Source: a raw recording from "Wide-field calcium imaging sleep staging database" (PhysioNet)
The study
A collection of GCaMP recordings from 12 mice at 16.81 Hz, each 10 s epoch scored by the authors as wake, NREM, REM or artefact. This is one recording of many; the minute was picked to include a change of state if there was one, not for what it shows, so it may be uneventful.

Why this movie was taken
Live widefield imaging of the whole dorsal cortex of mouse Ms5, as processed by the authors. The authors' scores are REM sleep for 0-30 s and awake for 30-60 s; no stimulus is mentioned. GCaMP reports calcium; single cells are not resolved. One panel, front of the brain apparently up, outside the brain black. Mid-grey is baseline, white +3.8%, black -3.8%, with one contrast for the whole movie. The whole-brain mean appears to have been removed, so shared slow waves are hidden and regions can look opposed. There are 504 frames over 60 s, each the mean of 2 (about 0.12 s per frame); enlarged 4-fold, scale not recorded. Genotype and any correction for blood signal are not stated.

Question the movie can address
How does the pattern of relative calcium signal across the dorsal cortex behave over this minute, and does it differ between the scored states?

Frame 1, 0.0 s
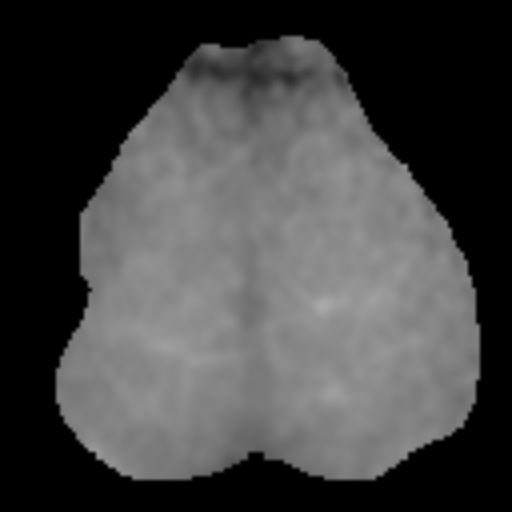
The dorsal cortex of a mouse is seen here as one sheet, with frontal and motor areas at the front, somatosensory areas to the sides, retrosplenial cortex along the posterior midline and visual areas at the back. GCaMP fluoresces more when calcium enters active neurons, so each point pools many cell bodies and much neuropil. Thalamic input, local and callosal connections, and brainstem and basal forebrain modulators normally shape this activity. In REM sleep, other work finds high cholinergic tone with noradrenaline and serotonin nearly silent; on waking the monoamines return and sensory and motor drive resumes. The recording tests whether that switch, scored at 30 s, changes how calcium is distributed between areas.

Now, in scored REM, most of the cortex sits close to the baseline relative signal, with no area strongly set apart and the hemispheres broadly alike. That does not mean quiet neurons, because activity shared by the whole cortex has been subtracted. The lowest signal forms a band across the frontal pole and a weaker strip along the midline. These follow the probable course of large veins and sinuses, as the fine posterior lines may follow smaller vessels, so blood volume or slight brain movement could contribute as well as calcium.

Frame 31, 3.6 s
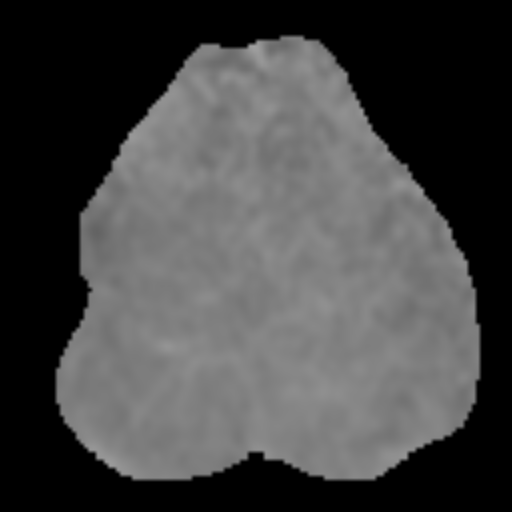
Still in scored REM, the cortex loses its front-to-back difference. The low frontal band and midline strip are deepest at about 1.1-1.4 s, then weaken together from about 2 s and are nearly gone by 3.6 s. Frontal cortex has therefore risen relative to the rest, or posterior and lateral cortex has fallen, which mean subtraction cannot separate.

The two low zones share a time course and follow the probable venous sinuses, which favours a vascular contribution: as venous blood volume falls, the blood absorbs less light and the fluorescence above it recovers. Other work finds that cortical blood volume rises far above its waking range during mouse REM, as a climb lasting tens of seconds (PMC7758068), so a change over one or two seconds would be a faster ripple on that state and need not involve waking. A change in frontal and midline neuronal calcium remains possible.

No dorsal area stands out afterwards. What remains is a low strip along both lateral margins, probably over lateral somatosensory cortex, about 0.4-0.5% below baseline and well beyond the surrounding flicker, although edge effects could contribute.

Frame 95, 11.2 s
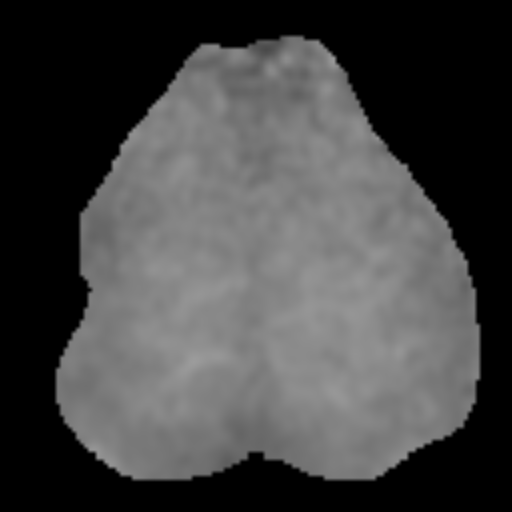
The cortex stays in scored REM, and its front-to-back difference proves to be recurrent. Frontal cortex falls again relative to the rest by 6.1 s to a trough near 6.8 s (about -0.9%), is level by 8.2-8.7 s, dips a little less at 9.9 s (about -0.7%) and has partly recovered by 11.2 s. The fade at 3.6 s was therefore one phase of a fluctuation lasting seconds, not a lasting shift.

The posterior midline, over retrosplenial cortex and the probable sagittal sinus, darkens with the frontal trough at 6.4-6.8 s and clears with it by 8.2 s. After 9.9 s it instead goes on darkening to 11.2 s while the frontal band is already weakening, so the two zones usually move together but can slip apart, which qualifies my earlier claim of a shared time course. Venous volume changes still fit the location, and slight brain movement could add to the frontal part, but local calcium changes are not excluded.

Medial parietal and somatosensory cortex sits slightly higher on both sides at each dip, most at 6.4-6.8 s. This may be a real bilateral rise, or merely the counterpart of the frontal and midline dips after mean subtraction.

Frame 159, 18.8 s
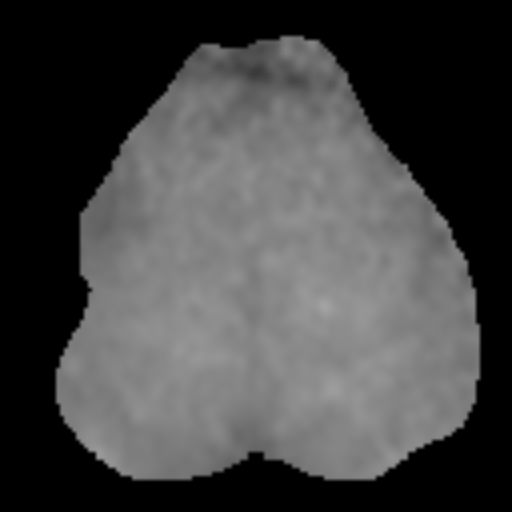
The cortex, still in scored REM, keeps returning to the same relative pattern, which becomes clearest at 17.5 s. Frontal cortex is weakly low at 12.5 s, falls by 13.7-15.0 s, partly recovers at 16.3 s, drops further at 17.5 s and eases again by 18.8 s. At 17.5 s the midline is low along nearly its whole length, while medial parietal and somatosensory cortex is raised on both sides; midline and parietal differences then fade together.

This joint rise and fall suggests one widespread fluctuation with fixed geography, probably including blood volume in the midline sinus and frontal veins. Yet the midline is distinct at 12.5 s while the frontal band is weak, so the coupling stays loose and a second source, such as local calcium or slight movement, is likely. The parietal rise recurs in the same place but remains small and could still be the counterpart of the dips. No wave crosses the cortex in these frames.

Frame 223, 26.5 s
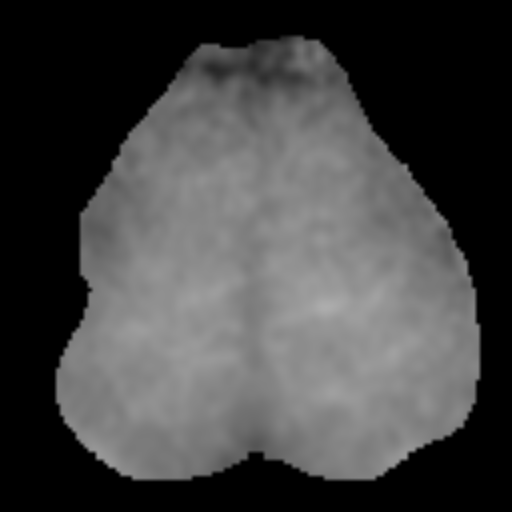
The cortex stays in scored REM and keeps cycling through the same relative pattern, with no sign yet of the scored waking. Frontal cortex holds a moderate deficit near -1% at 20.2 s, reaches a trough of about -1.5% near 22.2 s, is nearly level at about 25 s and then drops within a second and a half to about -1.6% at 26.5 s, deeper than the 22 s trough. The midline is already distinct at 20.2 s, deepens along most of its length with the frontal trough, and fades less completely.

Medial parietal cortex is slightly raised on both sides, but its brightest features are a small spot on one side, strongest at about 25.7 s, and fine lines that reappear in the same places. Such fixed, vessel-like detail favours a leftover blood-volume signal, or slight movement of vessels, over a travelling neuronal wave; a broad calcium rise beneath it is not excluded.

The lateral margins, probably over lateral somatosensory cortex, stay slightly low throughout, although edge effects could contribute.

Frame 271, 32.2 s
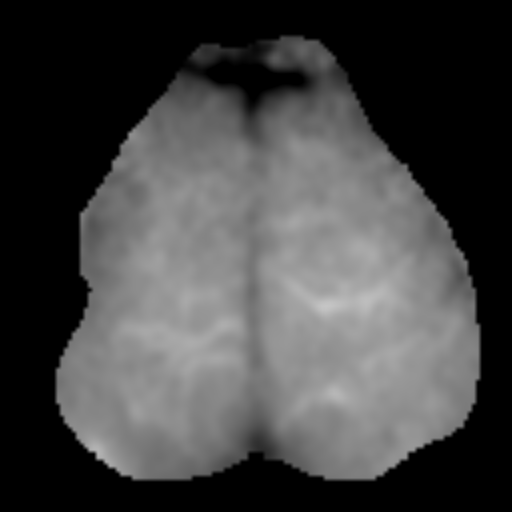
The cortex enters scored waking and, about two seconds later, shows its largest change so far. Before that, still in scored REM, frontal cortex sinks to about -1.8% at 27.1 s, one of the two deepest REM troughs, with the midline and parietal lines at their clearest. It only partly recovers, staying near -1.2% at 29.3-30.3 s, and is back at the REM trough level by 31.0-31.4 s. By 32.2 s part of the frontal band and adjoining midline falls to or below −3.8%, while the midline darkens along most of its length. Because scoring uses 10 s epochs, this may be the actual awakening.

The old geography is amplified rather than replaced. Branching lines over parietal and posterior cortex brighten on both sides, in a sharp vessel-like pattern that suggests a blood-volume change or brain movement. In other work, waking from REM constricts cortical arterioles and reverses the REM blood-volume rise within seconds (PMC7758068), and constriction can brighten calcium-insensitive fluorescence in vessel-shaped patterns (PMC12119086). A widespread calcium rise could also leave the GCaMP-poor sinuses relatively dark after mean subtraction. The broader parietal rise, stronger in one hemisphere, may include neuronal activation, but this signal cannot isolate it.

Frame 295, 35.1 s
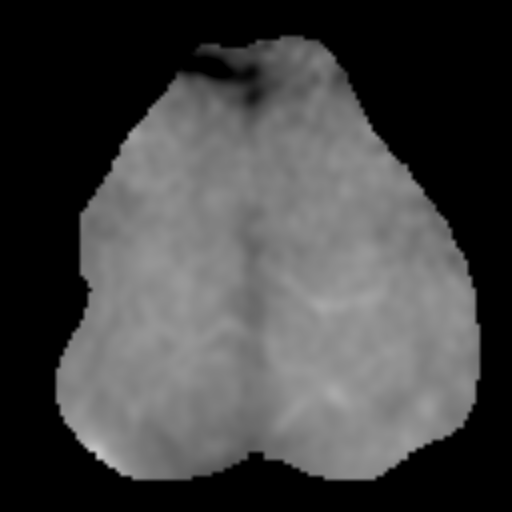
The cortex, now scored awake, passes the peak of its large transient and settles back toward an even relative pattern. Parietal cortex is most raised at 32.4 s and the midline most distinct at about 32.6 s, whereas the frontal deficit widens until about 33.6-33.8 s, when the branching lines over parietal cortex are also sharpest. Frontal band and lines are still strong at 34.1-34.6 s and have weakened clearly by 35.1 s. Lateral somatosensory cortex rises slightly, first mainly in one hemisphere and by 33.6 s in both, then eases back.

A lasting waking constriction of cortical vessels, which I offered earlier, should not fade this fast, so a brief blood-volume swing or brain movement during arousal now seems likelier, unless filtering removed a sustained change. Frontal cortex recovers almost fully on one side but stays very low on the other, an asymmetry that also fits veins or movement better than a shared bilateral calcium change.

The remaining midline low is weaker but no wider than before, so it still looks like the sinus itself; nothing here singles out retrosplenial cortex beside it.

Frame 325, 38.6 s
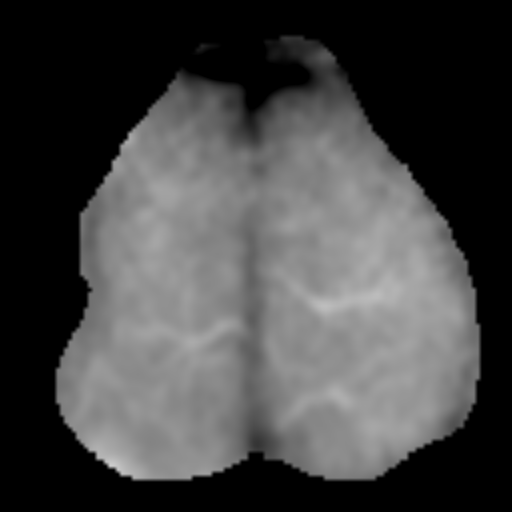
The awake-scored cortex rebuilds the large frontal and midline pattern, so the fading I described at 35.1 s was only a pause, not the end of the waking response. Frontal cortex is most nearly level at 35.7 s, with one low spot left at the midline; a patch on one side flashes dark at 35.9 s, the deficit covers both hemispheres by 37.1 s, shrinks somewhat at 37.4-37.9 s and is widest at 38.6 s. Over the same three seconds the midline darkens and the branching parietal lines sharpen on both sides.

Regrowth over seconds, in fixed vessel-like places, fits a swing in blood volume better than a single twitch. Yet the rim of posterolateral cortex in one hemisphere brightens sharply at 35.1-37.9 s, most at about 35.8 s, beside the one-sided frontal flash; such edge-bound changes suggest that the brain also moved. Vessel constriction on waking is possible again, with faster fluctuations on top. The midline low keeps its width as it deepens, as expected of the sinus.

Lateral somatosensory cortex rises slightly, earlier and more strongly in one hemisphere. Sensory activation is possible, but mean subtraction could produce part of this rise.

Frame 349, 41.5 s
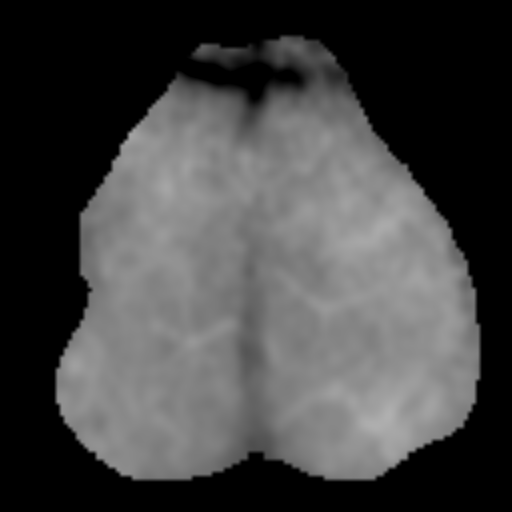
The awake-scored cortex holds its large frontal deficit for the whole interval instead of cycling back to level as it did in REM. The core of the frontal band stays at or below −3.8%, narrowing at 40.1 s, widening by 40.6-41.0 s and narrowing again at 41.5 s. Such persistence favours a sustained waking change in blood volume or brain position, with faster fluctuations on top, over a single twitch.

The branching parietal lines stay sharp until about 41 s and lose about a quarter of their contrast by 41.5 s, just as the frontal band starts to narrow. Lines and band therefore fade together, as one shared source, or linked veins and arteries, would make them do. The posterior midline also stays low.

In one hemisphere, lateral somatosensory cortex is raised at 39.1-39.6 s, more than on the other side; then posterolateral cortex, probably lateral visual areas, which had been brightening slowly for some seconds, forms a broad raised patch, clearest at 40.6-40.8 s and still present at 41.5 s. Its breadth makes local neuronal calcium more plausible here than for the lines, but one-sidedness leaves movement or uneven blood volume possible.

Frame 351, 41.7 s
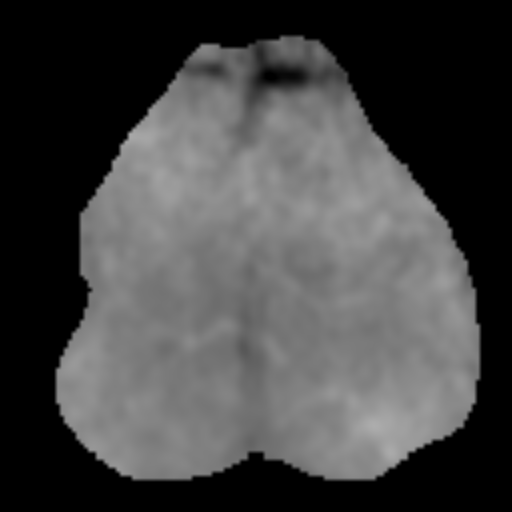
The awake-scored cortex loses much of its frontal deficit within about a quarter of a second, mostly after 41.6 s. In one hemisphere the frontal band, at or below −3.8% until then, shrinks to a small, weaker strip, while the other side keeps a deep patch beside the midline. Blood volume usually drains over a second or more, so a step this abrupt and lopsided fits a slight shift of the brain under the frontal veins better. A fast rise in frontal calcium is possible, but would not obviously follow the band's sharp edges. This shifts my 41.5 s reading of the sustained deficit toward brain position, with blood volume perhaps contributing.

The parietal lines also fade in part, and medial parietal cortex dips slightly on both sides, which mean subtraction could cause as frontal cortex rises. The posterolateral patch in one hemisphere weakens but persists through the step, so it probably has at least a partly separate source, possibly local calcium.

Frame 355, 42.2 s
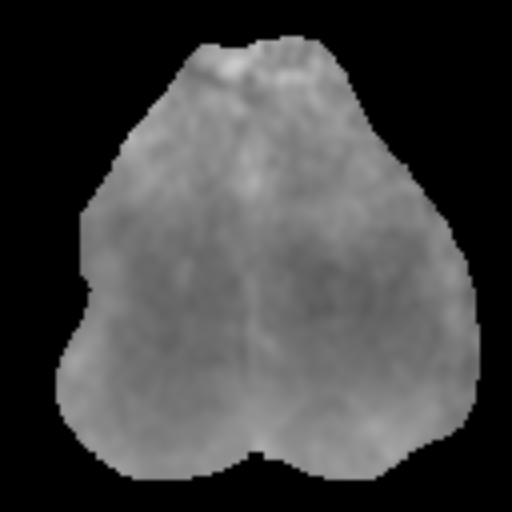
The awake-scored cortex reverses its relative pattern in under half a second. Frontal cortex keeps its low band until 41.9 s, loses most of it by 42.0 s and stands above baseline by 42.2 s. The midline low also disappears, with a slight rise over medial frontal cortex and a faint raised line farther back. This speed and the fixed frontal and midline places still favour brain movement over slow venous drainage.

Meanwhile, somatosensory and parietal cortex becomes broadly low on both sides, deeper in one hemisphere, while posterior visual and far lateral areas stay higher. I earlier called this dip a possible product of mean subtraction, but a uniform offset cannot by itself carve out such a regional patch. Its smooth, bilateral shape makes neuronal calcium plausible: frontal, medial and visual areas may have risen faster than somatosensory cortex. Pixel-wise regression of the mean, or tilt of the brain, could also produce it.

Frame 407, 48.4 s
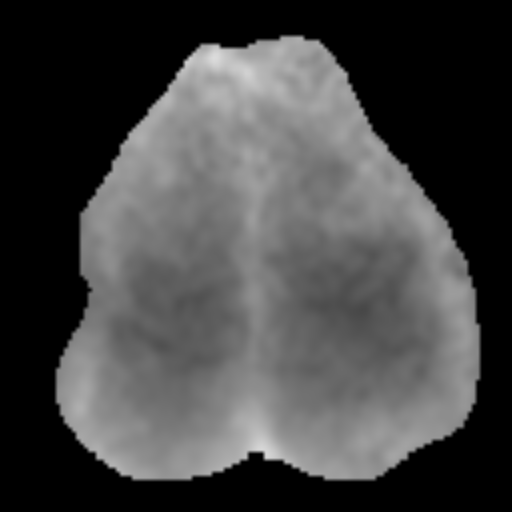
The awake-scored cortex returns repeatedly to the reversed pattern instead of passing through it once. The reversal first peaks at 42.6 s, with frontal cortex near +1.9% and somatosensory and parietal cortex near -0.9%, and mostly levels by 43.3-44.0 s. Somatosensory and parietal cortex then drops on both sides to about -1% at 44.7-45.3 s, partly recovers by 46.0 s and is equally low again at 48.1-48.4 s. The midline, posterior visual cortex and lateral margins stay higher, brightest at the posterior midline. This is opposite to the slight parietal rise of REM, but it appeared some 12 s after scored waking, so waking alone does not explain it.

A smooth, recurring bilateral dip fits brain movement less well than I suggested at 42.2 s. Somatosensory neurons may be less active than retrosplenial and visual ones; in other sleep-wake imaging with the shared signal removed, visual and retrosplenial cortex vary together and largely apart from somatosensory cortex (PMC9653484). Alternatively, a cortex-wide calcium fall or blood-volume rise, strongest centrally, could leave the sinus and margins relatively bright after mean removal.

Small frontal lows return at 43.5-44.3 s and 46.4 s, the last while parietal cortex is still low, so the frontal signal is at least partly separate.

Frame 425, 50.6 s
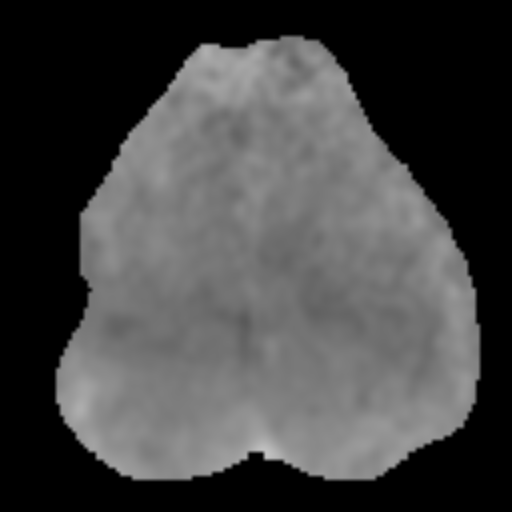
The awake-scored cortex holds and slightly deepens the reversed pattern for about another second, then loses most of it in the next. Somatosensory and parietal cortex stays low on both sides through 49.6 s (about -1.1%) while the midline remains raised and the frontal pole climbs to about +2% by 49.4 s. All three contrasts weaken from 49.7-49.9 s; by 50.6 s the midline strip is gone and about a third of the parietal low remains. Their joint fading suggests one widespread fluctuation, but cannot separate neuronal calcium from blood volume.

At one frontal edge, a small spot is dark at 49.5 s, bright beside a dark neighbour at 49.9 s, and very dark, with curved lines behind it, at 50.2 s. Such sharp, one-sided reversals probably come from movement of the brain, a vessel or something over the window, not from neurons. The spot appears just before the parietal dip fades, so the mouse may have moved and recruited somatosensory neurons, as running and whisking do in other work (PMC6565743), but this is a guess.

The posterior midline and one posterolateral margin stay slightly raised, so these probably have a partly separate source.

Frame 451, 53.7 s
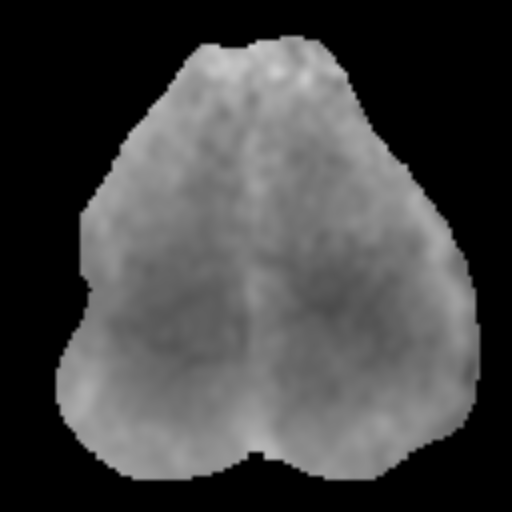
The awake-scored cortex falls back into the reversed pattern, slowly at first and then abruptly. Somatosensory and parietal cortex is nearly level until 51.7 s, drifts slightly low on both sides by 53.2 s, and drops clearly by 53.7 s, more deeply in one hemisphere. Frontal cortex, midline, posterior visual cortex and lateral margins stand higher.

The half-second step suits neuronal calcium or slight movement better than blood volume alone, and the broad bilateral dip in the same place again favours calcium. The raised midline is a narrow strip extending into frontal cortex, which fits the sinus better than retrosplenial activation, weakening that part of my 48.4 s reading. A calcium fall across the cortex, with little in the sinus, could produce this after mean removal.

Frontal cortex first shows a thin low band and a streak beside the midline, strongest at 51.7-52.1 s, which fade before the main parietal drop. These vein-like lows probably reflect blood volume or movement and remain partly separate.

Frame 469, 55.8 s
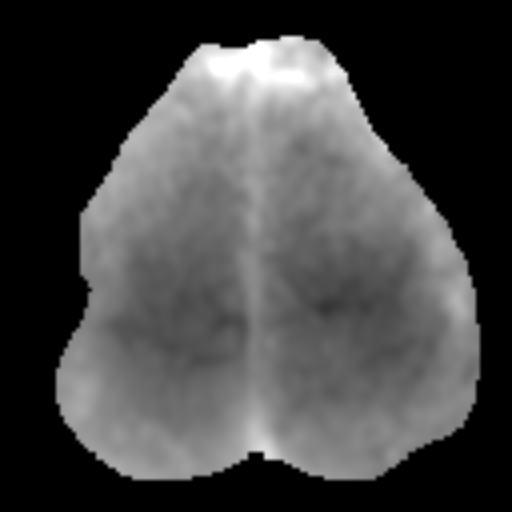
The awake-scored cortex eases out of the reversed pattern and then re-enters it with a much stronger frontal component. Somatosensory and parietal cortex becomes less low on both sides by 54.4-54.8 s, then sinks again from 55.1 s and is deepest at 55.8 s. Frontal cortex, already raised mainly on one side, brightens further from 55.1 s and by 55.8 s reaches or exceeds +3.8% across much of the pole, while the midline sharpens into a narrow raised strip along its whole length.

Thin dark lines also emerge within the parietal low on both sides. With frontal pole and midline high and parietal lines low, this is roughly the early waking transient with its sign inverted, suggesting one source that swings both ways. Blood volume fits: dilating parietal vessels would absorb more light, whereas those near waking may have constricted. The clearest line inverts in place, without the paired bright and dark edges that a sideways slip of the brain would give, though tilt or a focus change could still contribute. I therefore leaned too far toward calcium at 53.7 s, although a neuronal change beneath the smooth dip remains possible.

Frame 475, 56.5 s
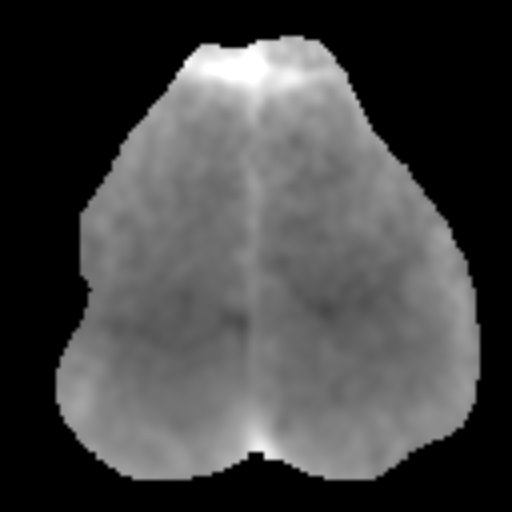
The awake-scored cortex holds the reversed pattern to about 56.2 s, then begins to lose its parietal part while the frontal part stays strong. Somatosensory and parietal cortex is about as low on both sides at 56.2 s as at 55.8 s, so 55.8 s was not a clear trough, and it moves back toward baseline by 56.5 s. The frontal pole stays at or above +3.8%, increasingly in one hemisphere, and the posterior midline also stays high.

The anterior midline brightens briefly at 56.2-56.3 s, joining the frontal band in a T shape. This resembles the place where frontal veins meet the sagittal sinus, so lower venous blood volume or slight brain movement is likelier than frontal calcium.

As the broad parietal low weakens, short dark lines and spots persist within it on both sides, probably vessels. The single source I suggested at 55.8 s is therefore too simple: the smooth dip is at least partly separate and may include neuronal calcium.

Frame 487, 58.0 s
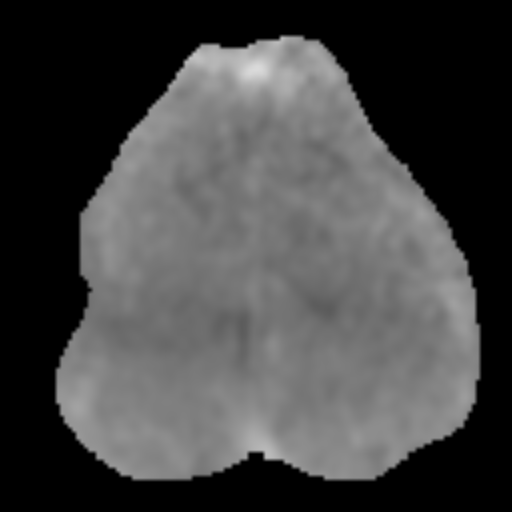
The awake-scored cortex leaves the reversed pattern and by 58.0 s is close to an even relative signal, though its parts decay differently. The frontal pole declines overall, becoming patchy by 57.0-57.3 s and shrinking to a small raised spot at the midline. Somatosensory and parietal cortex instead eases at 56.8-57.0 s, sinks again on both sides at 57.1-57.4 s, and only then fades. The parietal recovery I described at 56.5 s was therefore only a pause.

The midline strip also weakens and sharpens again at 57.3 s, without a matching rebound of the whole frontal pole. The renewed parietal dip is small, under 0.2%, and fast for blood volume alone. It is little larger than the quick flutter that runs through parietal cortex during this waking stretch, so a breath, a slight movement or a brief calcium fluctuation shared across much of the cortex would all do, and none is favoured. The slower frontal decay suits venous refilling, while short dark lines persist in parietal cortex, so a vessel-related signal outlasts most of the smooth dip.

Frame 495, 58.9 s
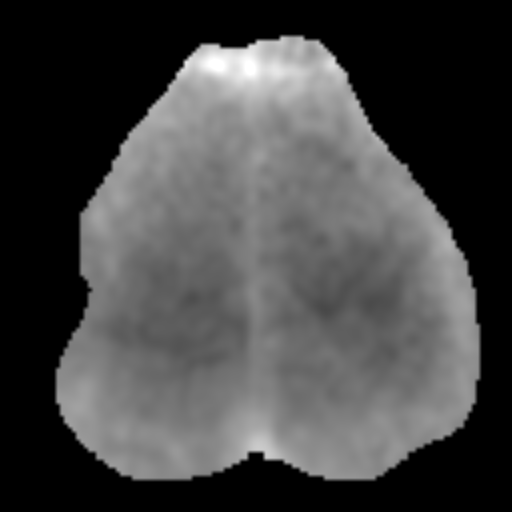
The awake-scored cortex rebuilds the reversed pattern, slowly and then abruptly, so the even state at 58.0 s was another pause. Somatosensory and parietal cortex drifts low on both sides from 58.1 s, first most evident as a posterior parietal band in one hemisphere, and falls clearly by 58.8-58.9 s to about -0.9% on each side. The frontal pole and midline rise over the same second, gradually at first and then together with the parietal drop: by 58.9 s the pole reaches about +3.8% or more in places and the midline is a narrow strip.

No part clearly leads, and short dark vessel-like lines return within the parietal low as it deepens. Frontal pole, midline, smooth dip and lines thus move as one pattern again, as at 55.8 s. Blood volume or slight brain movement would explain the lines; the final step is fast for blood volume alone, so movement, or a neuronal calcium fall that leaves the sinus relatively bright after mean removal, may contribute.

This pattern has recurred only since about 42 s. Early scored waking instead amplified the REM pattern, so neither geography simply marks wakefulness.

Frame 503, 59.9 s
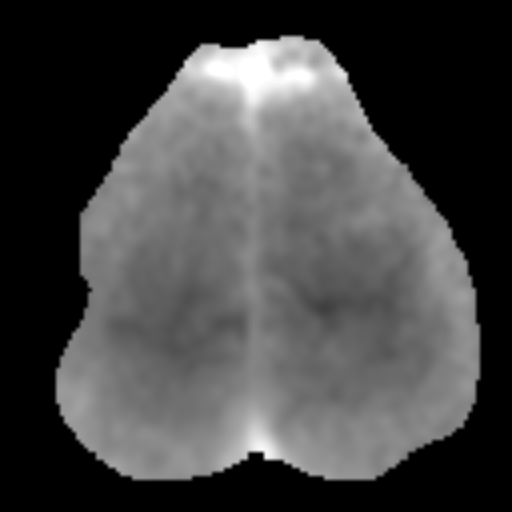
The awake-scored cortex ends the minute still in the reversed pattern, with its frontal part growing while its parietal part levels off. The frontal pole goes from patchily raised to a nearly continuous band at or above +3.8% by 59.5 s, extending down the anterior midline as the T shape seen near 56 s, and the posterior midline also brightens. Somatosensory and parietal cortex stays low on both sides, without clearly deepening after 59.3 s, but short dark lines sharpen further within the dip by 59.4-59.5 s.

The growing lines and T shape beneath a steady smooth dip suggest that vessels, more than neurons, drive this last change. Opposite signs in the sinus and parietal vessels suit slight brain displacement, or dilating parietal vessels with draining frontal veins, better than calcium alone; a neuronal fall may underlie the smooth dip.

Over the minute, REM gave modest frontal-midline lows, whereas scored waking gave larger swings of both signs. Waking thus differed here mainly in amplitude and variety, but one unseparated recording cannot assign this to neurons.

